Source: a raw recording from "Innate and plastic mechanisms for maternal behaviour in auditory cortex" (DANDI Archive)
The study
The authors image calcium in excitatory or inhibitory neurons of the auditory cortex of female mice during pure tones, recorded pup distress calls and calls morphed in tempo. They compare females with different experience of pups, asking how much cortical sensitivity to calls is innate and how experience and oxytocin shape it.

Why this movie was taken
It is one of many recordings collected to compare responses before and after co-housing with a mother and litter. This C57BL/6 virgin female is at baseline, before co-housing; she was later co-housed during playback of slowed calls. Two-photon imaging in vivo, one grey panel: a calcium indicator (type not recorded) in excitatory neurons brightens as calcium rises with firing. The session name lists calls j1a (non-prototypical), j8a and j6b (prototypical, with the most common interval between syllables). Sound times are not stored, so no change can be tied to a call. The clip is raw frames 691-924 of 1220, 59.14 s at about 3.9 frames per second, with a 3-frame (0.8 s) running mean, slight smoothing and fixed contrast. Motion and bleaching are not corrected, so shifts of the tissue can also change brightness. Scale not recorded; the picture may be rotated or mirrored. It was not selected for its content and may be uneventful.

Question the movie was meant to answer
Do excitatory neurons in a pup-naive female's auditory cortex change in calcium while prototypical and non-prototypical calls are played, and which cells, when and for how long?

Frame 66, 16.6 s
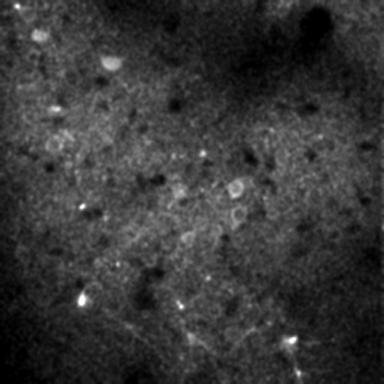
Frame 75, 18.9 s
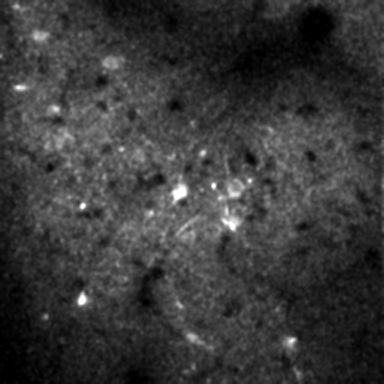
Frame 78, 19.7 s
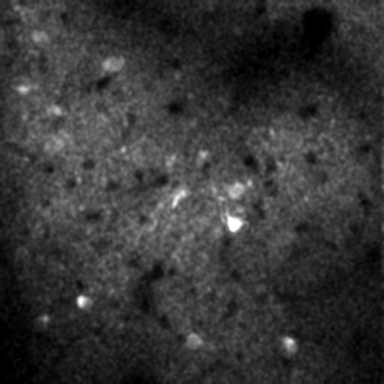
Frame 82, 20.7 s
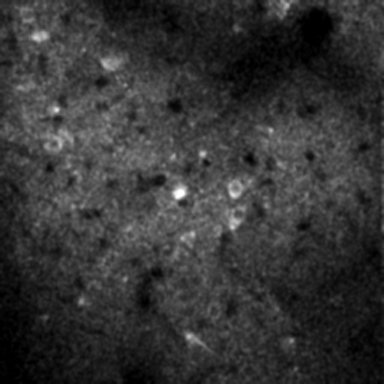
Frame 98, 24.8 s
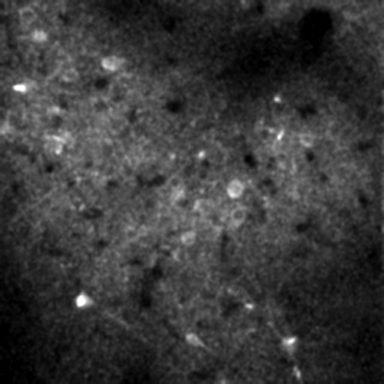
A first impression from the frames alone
Three widely spaced neurons repeatedly load with calcium together, as if they form one ensemble. The frames show the same three cells bright together around 16.6-19 s, 24.8-26 s, 38.9-42.2 s and 45.6-47 s, and mostly dim between. Neurons much nearer to each one stay unchanged. The tapered neuron next to the lower-right cell keeps its shape across several onsets, so depth alone is a poor explanation. Order varies: the lower-left cell leads the far-left body by 1-2 s in two of four episodes and starts with it in the others. Inference: shared input to a distributed ensemble, with onsets about 7-14 s apart. A sound schedule or slow spontaneous network activity could each set that spacing.

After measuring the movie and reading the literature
Three far-apart cortical neurons light up together repeatedly
In a mouse's hearing cortex, three neurons spread across the picture filled with calcium within two seconds of each other in four separate episodes of one minute-long clip and stayed correlated in a second clip, but they also fire apart, the second clip holds only two full joint episodes, and the cause cannot be read from the movie.

Two things count against a tight ensemble. In a second baseline clip all three cells joined in only 2 of 7 onsets of the far-left body, no more than chance (p=0.14), and in the main clip 33 distant triples of active sites are as tight as this one. The sound log, body-state signals and cell types are missing, so the cause is untested.

What is seen is sound. At the far left, lower left and lower right, three neurons load with calcium together: 4 of 4 onsets of the far-left body are joined by both others within 2 s (null mean 0.77, p=0.004). Of the others' onsets, 1 of 5 and 2 of 6 are solo. Correlations are 0.64-0.80 where shifted traces never exceed 0.48, and dropping any one episode leaves 0.59 or more; dropping all four leaves only the lower pair linked, at 0.39. The lower-left cell leads the far-left body by 1.6 and 1.9 s in two episodes and starts almost with it in two. Ten of ten chosen other somata, including near neighbours, change by 6% or less. Removing tissue shift, focus and overall brightness leaves the correlations. The 3-frame mean blurs timing but cannot link distant cells. Two cells reach the display ceiling, so amplitudes are lower bounds. The clip is under a fifth of the recording.

The trio was picked by eye. Corrected for 97 active sites, its tightness is borderline (50 of 1000 shifted sets match it), and 9 of 94 other sites follow it, some probably processes of the same cells. Other recordings therefore matter. The second baseline clip of this mouse shows all three cells at the same pixels, and the trio fixed beforehand correlates again at 0.45-0.60, weakest pair p=0.002, though that pair falls to 0.24 after motion regression. The post-retrieval clip shows no co-activity, but its plane has moved. All four other movies opened, two from other mice, show an excess of distant co-active sites.

The best reading, an inference, is ordinary shared drive to a loosely bound set. No fixed period appears in the onsets of either baseline clip; the test would miss about a third of schedules that lock only half the bursts. Recurring ensembles are known from mouse visual cortex and rat auditory cortex, and intermingled co-tuned cells from mouse auditory cortex. The archive abstract does not mention them; the paper could not be opened. What remains new is this one instance, a new case of a known kind.

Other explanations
1. Sound-locked co-tuning (a form of the best explanation; about 0.35 on its own). For: calls were played in both clips, and co-tuned cells are intermingled (PMC12685297). Against: a period test on 24 and 33 onset bursts finds none, p=0.93 and 1.0, shared p=1.0; it detects a planted 7 s schedule in 300/300 runs at 80% locking but only 192/300 at 50%. An irregular or weakly locked schedule stays possible.
2. Ongoing internally generated activity (about 0.35). For: irregular spacing, plateaus of seconds, variable order. Not separable from rival 1.
3. Arousal or movement gating, or a distinct cell type (about 0.15). For: A and B are small and compact; main-clip trio follows neuropil (0.47, null95 0.43). Against: not in the second clip (-0.20), and no coupling to image-motion magnitude (0.15, 0.12; nulls 0.31, 0.28), a poor proxy for arousal.
4. Chance pick among many active sites (about 0.08). For: corrected p about 0.05 in the main clip and the weak event count in the second. Against: second-clip correlation p=0.002.
5. Depth or motion artefact (about 0.04). Against: checks.
6. One cell seen three times (about 0.03). Against: separate soma-like bodies and solo onsets.

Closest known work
Nearest: PMC8376248 (passages read): two-photon ensembles in mouse visual cortex, found with circular-shift surrogates, recurring across same-day sessions and weeks. Same: method and recurrence. Differs: visual area. Left as new: only this instance in a pup-naive female's auditory cortex during call playback.
PMC6017807 (passages read): synchronous groups in rat auditory cortex, stable through a recording, about 72% matched between spontaneous and evoked epochs. Differs: electrodes, columns, anaesthetised rat, finer time scale.
PMC12685297 (passages read): co-tuned mouse auditory cortex cells are intermingled and widely distributed. Differs: tones and optogenetics.
PMC4460767 (passages read): VIP cells in auditory cortex are bipolar; a lead for the cell-type rival only.
PMC8387235 (passages read): same laboratory, auditory cortex photometry in co-housed virgins; mentions call-sensitive ensembles without cell-level co-activity.
PMC6737089, PMC7893178, PMC4697675 (search openings only): population events, ensembles or discrete states in auditory cortex.

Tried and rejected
Motion, focus and global brightness as cause: correlations survive regression. Motion-bout coupling: none. Fixed sound period: none found, with limited power at half locking. One episode carrying the result: no. Uniqueness or closure of the trio: rejected; 33 triples as tight, 9 further sites follow it. Event-level repeat in rec_15981186: not significant. Persistence after co-housing: not testable. A first registration script failed and was rewritten.

